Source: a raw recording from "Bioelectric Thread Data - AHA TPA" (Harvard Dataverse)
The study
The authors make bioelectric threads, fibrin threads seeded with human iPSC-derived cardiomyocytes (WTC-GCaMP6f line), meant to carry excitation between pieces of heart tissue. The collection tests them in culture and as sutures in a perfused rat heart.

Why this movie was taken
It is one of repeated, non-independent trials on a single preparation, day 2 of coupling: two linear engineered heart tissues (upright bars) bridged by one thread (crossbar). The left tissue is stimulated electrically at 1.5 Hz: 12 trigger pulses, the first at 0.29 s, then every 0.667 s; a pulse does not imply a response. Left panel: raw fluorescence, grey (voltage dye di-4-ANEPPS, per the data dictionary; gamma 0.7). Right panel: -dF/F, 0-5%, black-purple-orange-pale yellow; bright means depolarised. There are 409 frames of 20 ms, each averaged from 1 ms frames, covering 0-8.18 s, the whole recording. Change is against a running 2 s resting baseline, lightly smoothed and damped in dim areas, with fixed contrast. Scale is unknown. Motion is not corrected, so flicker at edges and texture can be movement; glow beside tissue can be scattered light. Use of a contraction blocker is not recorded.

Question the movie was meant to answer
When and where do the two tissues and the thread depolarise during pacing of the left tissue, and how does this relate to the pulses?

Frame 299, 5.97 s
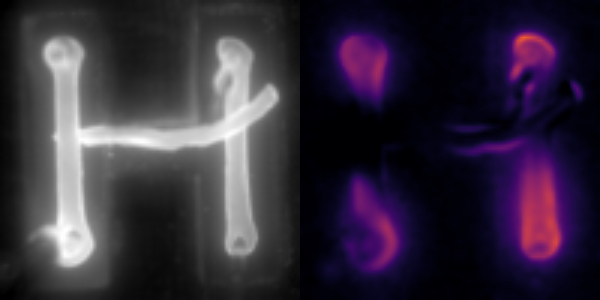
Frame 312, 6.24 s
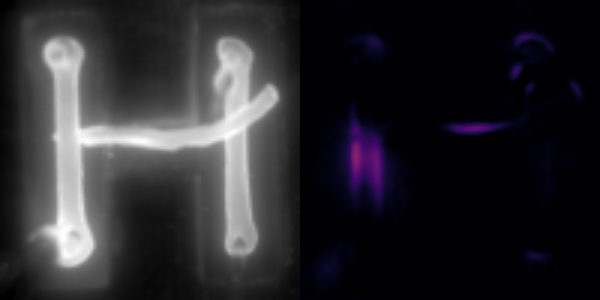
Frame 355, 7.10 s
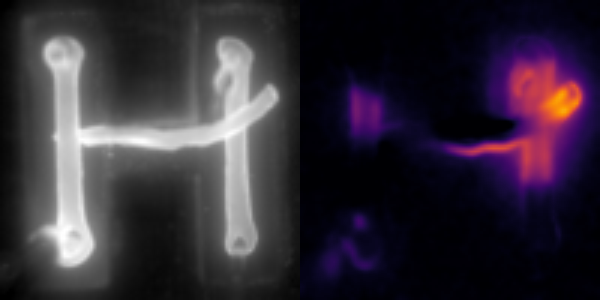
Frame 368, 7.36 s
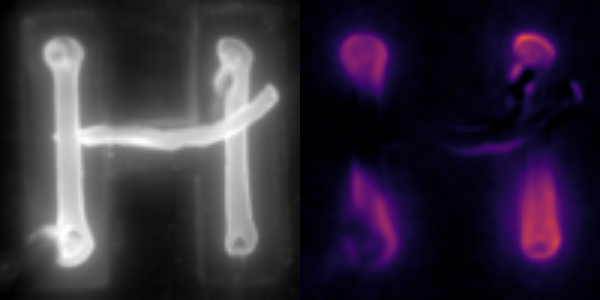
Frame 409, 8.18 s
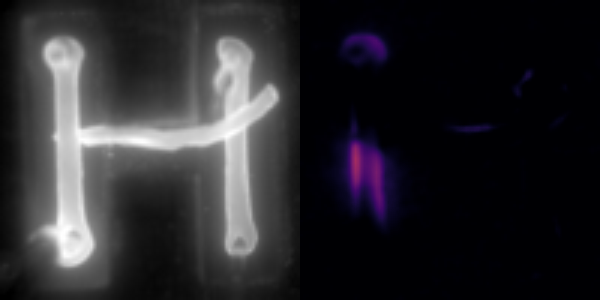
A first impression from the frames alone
The thread misses wave eleven although it has rested as long as before every relayed wave. Seen: the left tissue's eleventh wave lies across the junction at about 7.64-7.70 s and is in the upper arm and upper end by 7.94 s. The thread stays dark to 8.18 s, past the roughly 7.85 s expected from 2:1 transmission. Waves one, three, five, seven and nine crossed after a similar rest of about 1.1 s. Inference: refractoriness left by the thread's own last beat cannot be the sole cause. Either the current delivered or the thread's threshold must have drifted, or the blocked tenth wave left a concealed after-effect. Known: 2:1 block with growing delay and then an extra dropped beat resembles alternating Wenckebach periods. The event occurs once here, and the notes say two repeat trials answered wave eleven, so chance at a marginal junction is possible.

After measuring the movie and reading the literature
Lengthening junction delay ends in a skipped beat
A lab-grown heart-cell thread that answered every second beat of its neighbour did so slightly later each time, and in one of three recordings it then failed to answer once, which looks like an ordinary Wenckebach-type dropped beat, though the cause was not tested.

In movie 044 each pulse launches a slow wave up the left tissue and the thread relays every second one. It answers waves 1 to 9 (odd) and not wave 11: one miss against 17 answers in the three 1.5 Hz trials. The silence is real. The thread root changes 0.07%, against about 4.2% in answered waves, with about 0.3 s of recording left after the due time. The left wave is normal in size, shape and timing.

Before the miss, lag from left wave to thread grew from 0.394 to 0.433 s; it also grew in both replicates, which ended at 0.426 and 0.419 s and answered. With a fixed source period, later firing shortens the next rest, so the missed wave had 0.901 s, the shortest of the paced rests (14 answered, minimum 0.917 s). The ordering held in 24 of 24 measurement settings, but by less than one 20 ms frame. The first reader's 'rested as long' is thus only approximately true.

The reader's inference nevertheless has support. Unpaced, the same thread answered after 0.722 and 0.800 s (2 of 2), so recovery from its own last beat cannot be the sole cause. Pacing history or source strength must also matter; the left wave crossed the junction region more slowly under pacing (0.29-0.33 s) than in those unpaced beats (0.22 s). The junction is rest-sensitive: lag was 0.19 s after long rest and 0.30 s after short (2 waves each).

The other junction, in 056, shows the pattern fully: lag 0.184 to 0.251 s, a drop, reset to 0.112 s, rise to 0.284 s, another drop. But rests of 0.452 and 0.451 s there gave different lags, so rest alone does not set lag. Growth is not inside the thread, whose transit is constant.

I read the miss as a Wenckebach-type drop on 2:1 transmission, about 65% likely. Seen: lag growth, miss, location. Untested: cause. Slow drift during each recording, effects of blocked beats and chance remain open. Deciding tests, inserted pauses and many drops, cannot be done on these files. All movies are one preparation.

Could processing create it? Averaging to 20 ms and interpolating could shift onsets by milliseconds, so the 16 ms rest margin is fragile. Baseline, damping and lossy display could not erase a 4% signal, and the whole recording is shown, but its end hides what follows.

The record reports only successful propagation; no paper was found. Wenckebach-like delay is mentioned for implanted engineered tissue (PMC12477673), so this is a new case of a known kind.

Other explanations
(a) Slow drift of excitability or source strength within each recording (sustained pacing, illumination), without feedback from the last beat: about 20%. For: lag climbs nearly monotonically in 3 of 3 trials and starts lower in the next; thread amplitude falls about 4%; a short unpaced rest was answered. Against: within-thread and right-tissue conduction do not slow; lag in 056 reset to 0.112 s after one drop (1 of 1 drops followed by recovery). Also in 056, rests of 0.452 and 0.451 s gave lags of 0.227 and 0.284 s, so rest alone does not fix lag: this supports a drift or memory part.
(b) Concealed after-effect of blocked wave 10: about 7%. For: rest alone is insufficient, and 034 has no blocked wave between answered ones. Against: waves 2, 4, 6, 8 were blocked too and 4 of 4 were followed by relays; so were 10 of 10 blocked waves in 045-046. No subthreshold signal above glow, but that would be hard to see under the thread's tail.
(c) Chance at a marginal junction: about 6%. For: 1 miss in 18. Against: it falls on the longest lag and shortest rest (24 of 24 settings), though the chance of one miss falling there is not small evidence-free, given monotonic trends.
(d) Weak source wave, damping, clipping or file-end artefact: under 2%.
(e) Independent thread pacemaker mimicking 2:1: under 3%; phase locked in 3 of 3 trials and thread follows the left bar unpaced.

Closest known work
Nearest: PMC12477673 (opened by keyword passages). hiPSC-cardiomyocyte engineered tissues in rabbit heart couple intermittently at 2:1 to 4:1, and a 'Wenckebach-like phenomenon of progressively increasing coupling delay' was seen in at least one preparation, not significant by its test. Same: n:1 response with growing delay across a weak junction. Different: calcium signal, no thread, field-effect coupling proposed. What is left as new: a voltage map that places the delay growth at a tissue-thread junction, with constant conduction inside the thread, ending in a drop.
PMC6393571 (opened in full): defines alternating Wenckebach periods, 2:1 block with increasing conduction time ending in greater block; clinical AV node, two levels of block.
PMC5783887, PMC12900431, PMC6004416: not opened, search openings only; leads on 2:1 AV conduction, hiPSC-cardiomyocyte phase resetting, and contractile fibrin microthreads.

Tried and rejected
Hidden small response: none above glow. Weak source wave 11: normal. Slowing within the thread: none. Spur at the thread root in frames 382-388: the same early hump of about 0.1% precedes answered beats, so probably glow. Pulse-to-thread delays on the printed clock dropped because of its 0.25% error. A first attempt with the y62-70 reference and a 0.5 s window missed real relays; repeated with a 0.72 s window it agrees. My first draft treated partial recovery after the last beat as close to sufficient; the 034 rests of 0.722 and 0.800 s ruled that out as a sole cause. The 034 lags of 0.05-0.19 s quoted then used another arrival reference and are replaced by matched ones.

